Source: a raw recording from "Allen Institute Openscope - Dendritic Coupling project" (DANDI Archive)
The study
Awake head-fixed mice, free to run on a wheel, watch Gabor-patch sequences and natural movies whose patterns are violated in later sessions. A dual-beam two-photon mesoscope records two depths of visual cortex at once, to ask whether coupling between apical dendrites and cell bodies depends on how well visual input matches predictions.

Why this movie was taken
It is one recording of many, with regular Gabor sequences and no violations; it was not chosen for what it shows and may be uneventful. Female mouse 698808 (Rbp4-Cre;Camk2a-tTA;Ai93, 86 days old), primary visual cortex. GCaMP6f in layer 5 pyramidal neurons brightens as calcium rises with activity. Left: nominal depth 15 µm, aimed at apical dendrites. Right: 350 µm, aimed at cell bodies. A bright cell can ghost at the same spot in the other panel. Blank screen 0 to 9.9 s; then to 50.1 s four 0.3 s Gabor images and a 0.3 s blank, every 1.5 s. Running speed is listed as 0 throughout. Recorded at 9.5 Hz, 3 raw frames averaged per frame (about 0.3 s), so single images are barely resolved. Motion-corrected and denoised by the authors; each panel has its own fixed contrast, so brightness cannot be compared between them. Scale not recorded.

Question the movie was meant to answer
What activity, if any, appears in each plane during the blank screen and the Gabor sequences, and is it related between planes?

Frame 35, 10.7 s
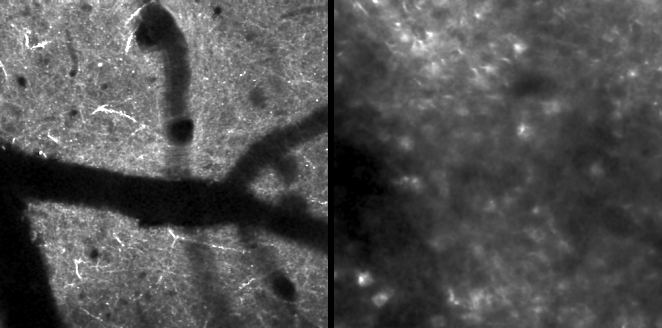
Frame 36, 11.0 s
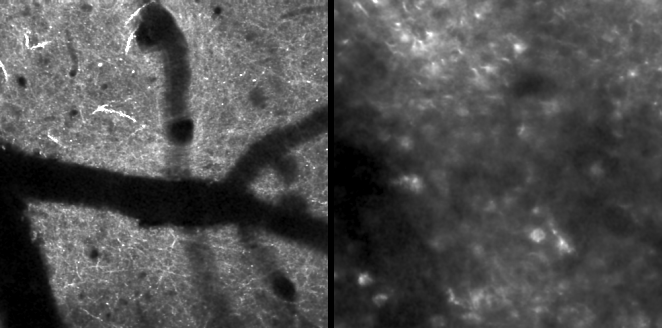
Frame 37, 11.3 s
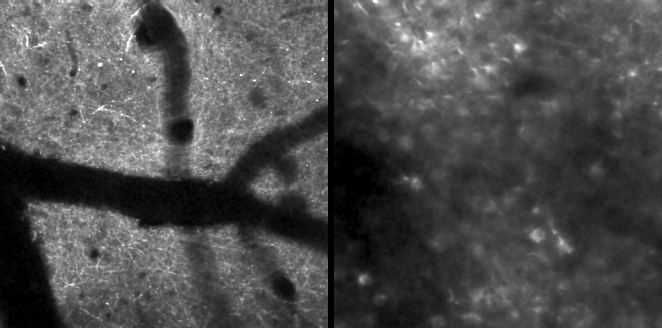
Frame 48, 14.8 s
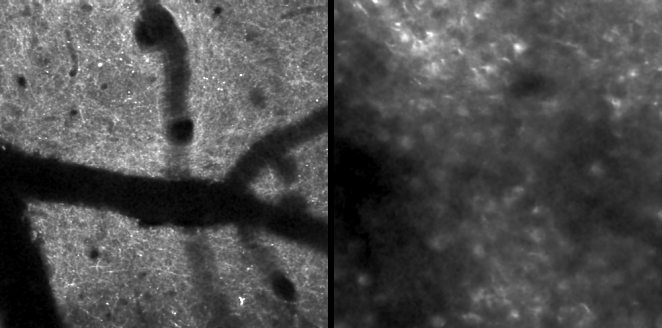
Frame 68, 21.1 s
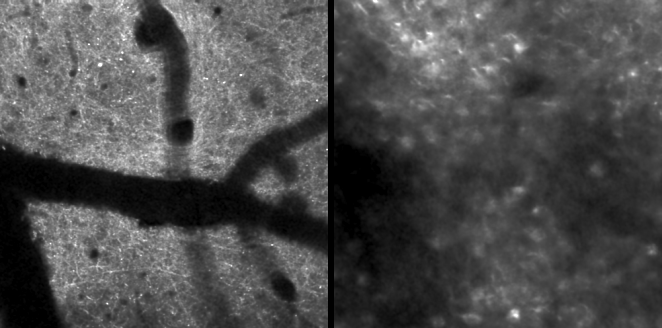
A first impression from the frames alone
One tuft set and one deep process light together three times. Seen: the same branches and the same deep process light at 10.7, 19.9 and 24.3 s. Per the notes, that process lights at no other time, and no bright tuft segment overlies it. Inference: one neuron carrying bursts to both depths, the best coupling candidate in the movie. A shared input to two cells would look the same. None of the later large bursts recruits the pair, so it is not simply a marker of network events.

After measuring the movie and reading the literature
Surface branches and one deep process fire together
In a resting mouse watching patterns, ten short surface-branch segments and one process about a third of a millimetre deeper brightened together in three of three events, which suggests but does not prove that they belong to one nerve cell, while the deep process also brightened weakly by itself once or twice.

The test that would settle this, tracing the trunk in a z-stack, cannot be run here; nor can events be counted over the whole session. What follows is one pair of structures in one movie.

A layer 5 pyramidal neuron spreads its tuft just under the brain surface while its body and lower dendrites lie hundreds of micrometres below. Two planes recorded at once can catch both ends, but nothing in the movie says which surface branch belongs to which deep structure. The first reader proposed one match.

The coincidence is seen. Ten surface segments outlined at the second event brighten again in the first and third; eight pass threshold at no other time. The deep hooked process has a large event in 3 of 3, and only 1 of 84 deep objects does so. The traces correlate at 0.90, against at most 0.38 when one is rotated. A search for pairs with at least three segments and three events found only this one, and none in 74 rotated controls; its rules were chosen after the pair was known. Motion is negligible and crosstalk is not seen.

Events one and three lie in wider bursts. The second is mostly this set, with only four small outside segments at lower thresholds. The hook is silent in three later bursts. Two cells sharing input are therefore less likely, not excluded. In another mouse, 21 of 150 deep objects matched some tuft segment against about 2 by rotation, so synchrony alone can make pairs.

The claim that the deep process lights at no other time is wrong. It rises weakly at frames 73-74 and 83-84, at about a fifth to a third of its paired size, without a tuft step. The later rise has the hook's shape; the earlier is mostly a neighbouring source. In the first event the deep signal also lags and outlasts the tuft.

I put one neuron at about 75%, as inference. Burst firing, dendritic spikes and a link to the stimulus are untested; averaging hides lags below 0.3 s, and the 50 s excerpt limits the count.

The same field appears in two later movies of this mouse, but the structures could not be found again. Of five other movies, one shows a clear two-event case, a cell body with six tuft segments.

No source paper was found. The biology is known: Francioni and colleagues (PMC6974354) found that almost all tuft events also appear in the soma, while about 40% of somatic events, mainly small, fade before the tuft. What remains is a candidate pair for the authors' full dataset.

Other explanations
(a) Two neurons sharing input or belonging to one assembly, about 20%. For: events 1 and 3 occur in bursts; unpaired deep events; the lag in event 1; and in rec_15983654, 21 of 150 deep objects match some tuft segment against 1.95 by rotation, so synchrony can produce matches that need not mean one cell. Against: event 2 is mostly this set, three later bursts recruit neither, 1 of 84 deep objects matches. Rotation controls break network synchrony and so do not test this rival; the burst-size count in a check does so only in part. (b) Chance, about 4%: found by searching, three events, search rules chosen after the pair was seen; against it, 0 of 74 rotations gave such a pair. (c) Plane crosstalk, under 1%; a real cell-body ghost is visible in rec_15985144, so crosstalk is detectable. (d) Motion, denoising, averaging or excerpting, about 1%: averaging three raw frames hides lags under 0.3 s and makes nearby events look simultaneous, and the 50 s excerpt limits the count to three, but neither would select 1 of 84 deep objects three times. Denoising could smear in time but should not pair different places in two planes (inference; undenoised raw data of this session not available). (e) Fixed response to one Gabor image: onsets at 0.50, 0.96 and 0.87 s of the 1.5 s cycle, in 3 of about 27 cycles, so not a reliable response. The absence of paired events in the 9.9 s blank is too short to interpret.

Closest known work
Nearest, opened (passages): PMC6974354 (Francioni et al., eLife 2019), awake mouse V1 layer 5, semi-simultaneous imaging at two depths. Same: tuft-wide events, almost all tuft events also seen nearer the soma, and about 40% of somatic events (mainly small ones) lost before the distal tuft, independent of visual stimulation and locomotion. Differs: mainly GCaMP6s, planes 170 um apart, neurons reconstructed from z-stacks; here the planes are a nominal 335 um apart and identity is inferred. Left as new: only one unproven example at the wider separation during Gabor sequences. PMC10860604 (passages opened): same kind of stimulus, dendrites and somata not from the same neurons; it cites Beaulieu-Laroche et al. 2019 (not opened) for strong coupling. PMC10192216 (not opened; abstract opening): dataset of somata and apical dendrites.

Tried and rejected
A looser two-event, r>0.8 search gave 2 deep matches in the main movie against 0.3 by rotation, one of them poor (deep 48 and 96 against tuft 79 and 96), so a stricter rule was used; it was chosen after the pair was known. In rec_15983654 many weak matches passed (21 against 1.95 by rotation), so correlation alone was not taken as identity. 'Every active tuft segment at event 2 belongs to the set' was partly circular and was narrowed after lower thresholds showed 4 small outside segments. A general deep delay was rejected because events 2 and 3 peak together. Reading the same ROIs in the aligned same-mouse movies gave at most 4 of 10 tuft ROIs together and no joint event; a hook-ROI peak in rec_15985833 (frame 127) could not be identified as the same process. One script failed for a missing module.

